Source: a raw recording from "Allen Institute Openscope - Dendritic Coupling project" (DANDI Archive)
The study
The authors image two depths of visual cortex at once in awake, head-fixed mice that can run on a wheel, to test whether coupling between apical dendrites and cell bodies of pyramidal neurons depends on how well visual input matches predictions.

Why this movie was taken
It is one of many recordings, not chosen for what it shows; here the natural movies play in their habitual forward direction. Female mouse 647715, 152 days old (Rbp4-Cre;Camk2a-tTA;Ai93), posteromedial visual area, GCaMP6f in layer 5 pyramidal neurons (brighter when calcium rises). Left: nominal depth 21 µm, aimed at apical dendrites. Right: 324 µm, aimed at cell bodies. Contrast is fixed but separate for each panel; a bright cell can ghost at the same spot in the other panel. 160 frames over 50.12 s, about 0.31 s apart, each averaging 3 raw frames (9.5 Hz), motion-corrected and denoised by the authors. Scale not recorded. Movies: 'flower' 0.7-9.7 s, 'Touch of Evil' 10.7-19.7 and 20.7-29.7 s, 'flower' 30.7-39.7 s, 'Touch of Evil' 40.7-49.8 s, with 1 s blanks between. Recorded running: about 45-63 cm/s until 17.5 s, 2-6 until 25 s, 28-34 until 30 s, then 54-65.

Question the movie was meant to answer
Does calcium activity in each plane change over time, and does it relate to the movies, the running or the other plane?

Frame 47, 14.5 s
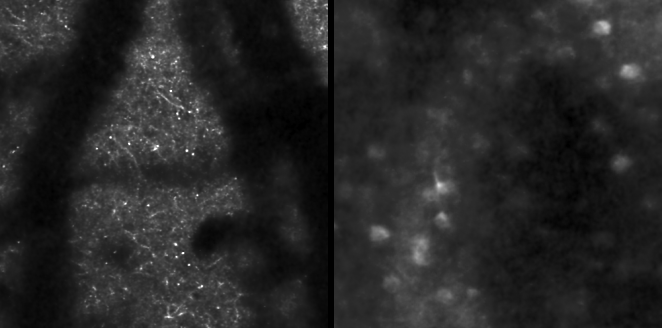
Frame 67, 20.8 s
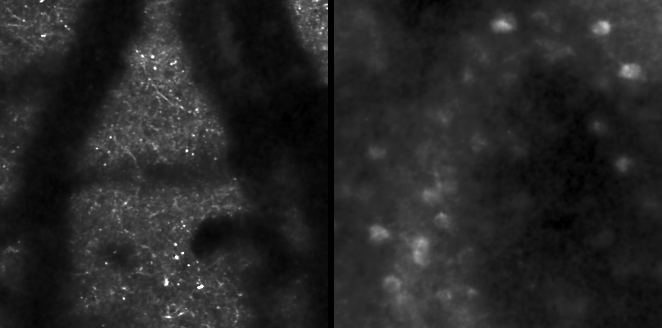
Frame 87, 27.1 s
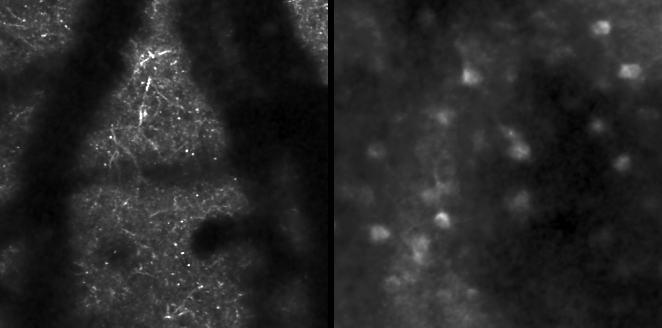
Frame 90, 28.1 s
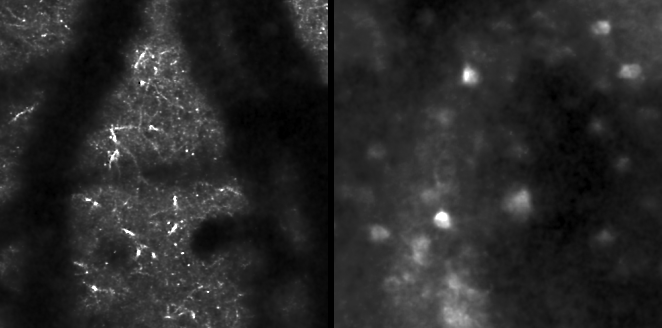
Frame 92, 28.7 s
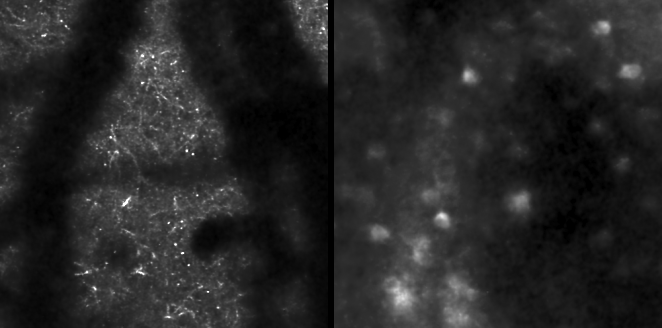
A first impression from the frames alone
Tuft branches join one neuron's bursts at one moment of 'Touch of Evil' but hardly at others. Seen: the paired neurites flare about 3 s into all three showings (13.9, 23.6, 43.8 s) but little with the same soma's bursts at 12.0, 25.5 and 41.9 s, although its soma and process are then almost as bright at 41.9 s and also strong at 25.5 s. Known: tuft calcium depends on backpropagating spikes and on local tuft input. Inference: coupling in one cell may be gated by the movie moment, perhaps through feedback to layer 1. Only three showings, and display clipping hides peak size. A second cell's tuft, also driven at 3 s, could supply part of the signal.

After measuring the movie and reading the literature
Dendrite tips join only some cell-body bursts
Two thin branches near the brain surface lit up with three of one deep neuron's six larger bursts, each time about 3 seconds into the same film clip, but three days later what are probably the same branches lit up with its three largest bursts at three different film moments, so that clip moment is not required.

First, what could not be tested: no trunk was traced, no full-rate or unclipped traces exist here, and there are too few events to regress tuft on soma and clip time. The test that could be run on the film-moment claim came out against it.

Seen. In one layer 5 neuron of one mouse, two thin neurites near the surface flare with 3 of 3 bursts that fall 3 s into 'Touch of Evil' and strongly with 0 of 3 other larger bursts. Display clipping hides the soma's peak, so I re-measured it with pixels that never clip. Two of the failures are then smaller bursts; only the one at about 42 s is matched in size (105 units against 107-118). There T2 shows nothing above noise and T1 a weak but real rise. Soma size alone therefore does not fix the tuft response, on one matched event. A third neurite, T3, does not behave cleanly and is dropped.

Three days later the same soma can be registered by its neighbours, and the surface island with weaker agreement. Searching the whole superficial plane for places that respond at all three of that soma's largest bursts returns exactly two, one near each expected neurite; random frame triples give 0.09 on average. This makes it likely that T1 and T2 belong to this neuron. Those bursts fall at three different film moments, one in another clip, so the 3 s moment is not required.

Against this reading: T1 lies 14 px from its predicted place; T1 and T2 show a few small rises without the soma; T2's identity is not supported by the main movie outside the 3 s windows; a neighbour fires at one of the three later bursts; and a smaller, fairly fast soma rise recruited neither neurite, so burst speed alone is not the rule.

Untested. Why some bursts reach the tuft. Loss of weaker or less bursty spiking on the way is the ordinary account; added tuft input is the other. Frames of 0.31 s cannot separate them, and the authors' denoising could hide weak responses.

In print. The dataset record asks the question without an answer, and I found no paper on it. Francioni et al. (PMC6974354, opened) already report that about 40% of somatic events in V1 layer 5 neurons do not reach the tuft. What is left is a single-neuron case in PM with repeatable success at one clip time: a new case of a known kind.

Correction: my first version said a check had failed before printing a noise value. It had not; the value is in a check.

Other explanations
1. Coupling gated by that one film moment (the reader's): about 5% in strict form. For: 3 of 3 showings, and one size-matched failure. Against: recruitment at two other film moments, one in another clip, three days later.
2. Neurites of another, unseen cell sharing the drive: about 10%. For: no trunk traced; T1 and T2 about 165-180 px from the soma; T2 silent at 42 s; T1 rises at 31.5 s without the soma; in rec_15984610 T2 rises 9 at 21.8 s and T1 8 at 43.5 s without it; a neighbour at (100,210) fires at 46.3 s and a point near it correlates best with T1 there (0.81, against 0.53 at the soma). Against: that neighbour is silent at 27.1 and 34 s; the only two places tied to all three soma bursts are T1 and T2; the soma is the only deep structure rising in all three 3 s windows of the main movie.
3. Clipping, drift, crosstalk or processing: about 5%.
4. T3 is a different cell: likely. Its predicted place on the later day gives 10.4 against a null 95th percentile of 9.8 and maximum of 18.3. The claim is therefore kept to T1 and T2.
The remainder is left to causes not listed.

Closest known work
Nearest, opened: PMC6974354 (Francioni et al. 2019). V1 layer 5, awake mice: about 40% of somatic events are not detected in the tuft, mostly smaller ones; almost all tuft events appear in the soma; ex vivo, coupled events reflect high-frequency bursts or strong tuft input; visual stimulation and running do not change coupling. Same: somatic bursts that do not reach the tuft. Left as new: one neuron in PM under natural movies, with the success repeating at one clip time and a single size-matched failure.
PMC10860604 (opened): tuft and soma responses evolve differently over days, not in the same neurons.
PMC13537764 (opened): tufts and somata encode different task information in frontal cortex.
PMC7334021 (abstract only): layer 5 neurons of secondary visual cortex have less excitable dendrites.
Beaulieu-Laroche et al. 2019: known only as cited in papers above, not opened.

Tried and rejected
Clipping as the whole explanation: rejected with never-clipped pixels. Ghost in the superficial panel as a soma measure: too noisy (r 0.49-0.67). Two cells in the soma: core, lobe and process correlate at 0.95-0.98. Identity outside the 3 s windows of the main movie: frame-difference correlation at the soma 0.36 for T1, 0.14 for T2, -0.02 for T3, and T2's best deep match lies elsewhere; not decisive. Rise speed as predictor: fails at 42 s, and at 13.6 s in rec_15984610. Bleed from the neighbour at 46.3 s: the zoom shows the soma and its process brightening themselves, though some bleed cannot be excluded.
Tests not run because the files here do not allow them: trunk tracing in a stack, full-rate unclipped traces, all repeats, regression on clip time (too few events).
Selection: T1-T3 were chosen from the 3 s events, which favours those events. A symmetric search found no extended neurite common to the other three bursts, and the later-day search did not use the main-movie events.
Processing: the movies were denoised by the authors, three raw frames averaged and shown as 8-bit with gamma. Averaging and gamma apply alike to every event and are unlikely to make a roughly 5- to 20-fold difference between size-matched bursts, but denoising could suppress weak tuft responses, and 0.31 s frames hide spike frequency.

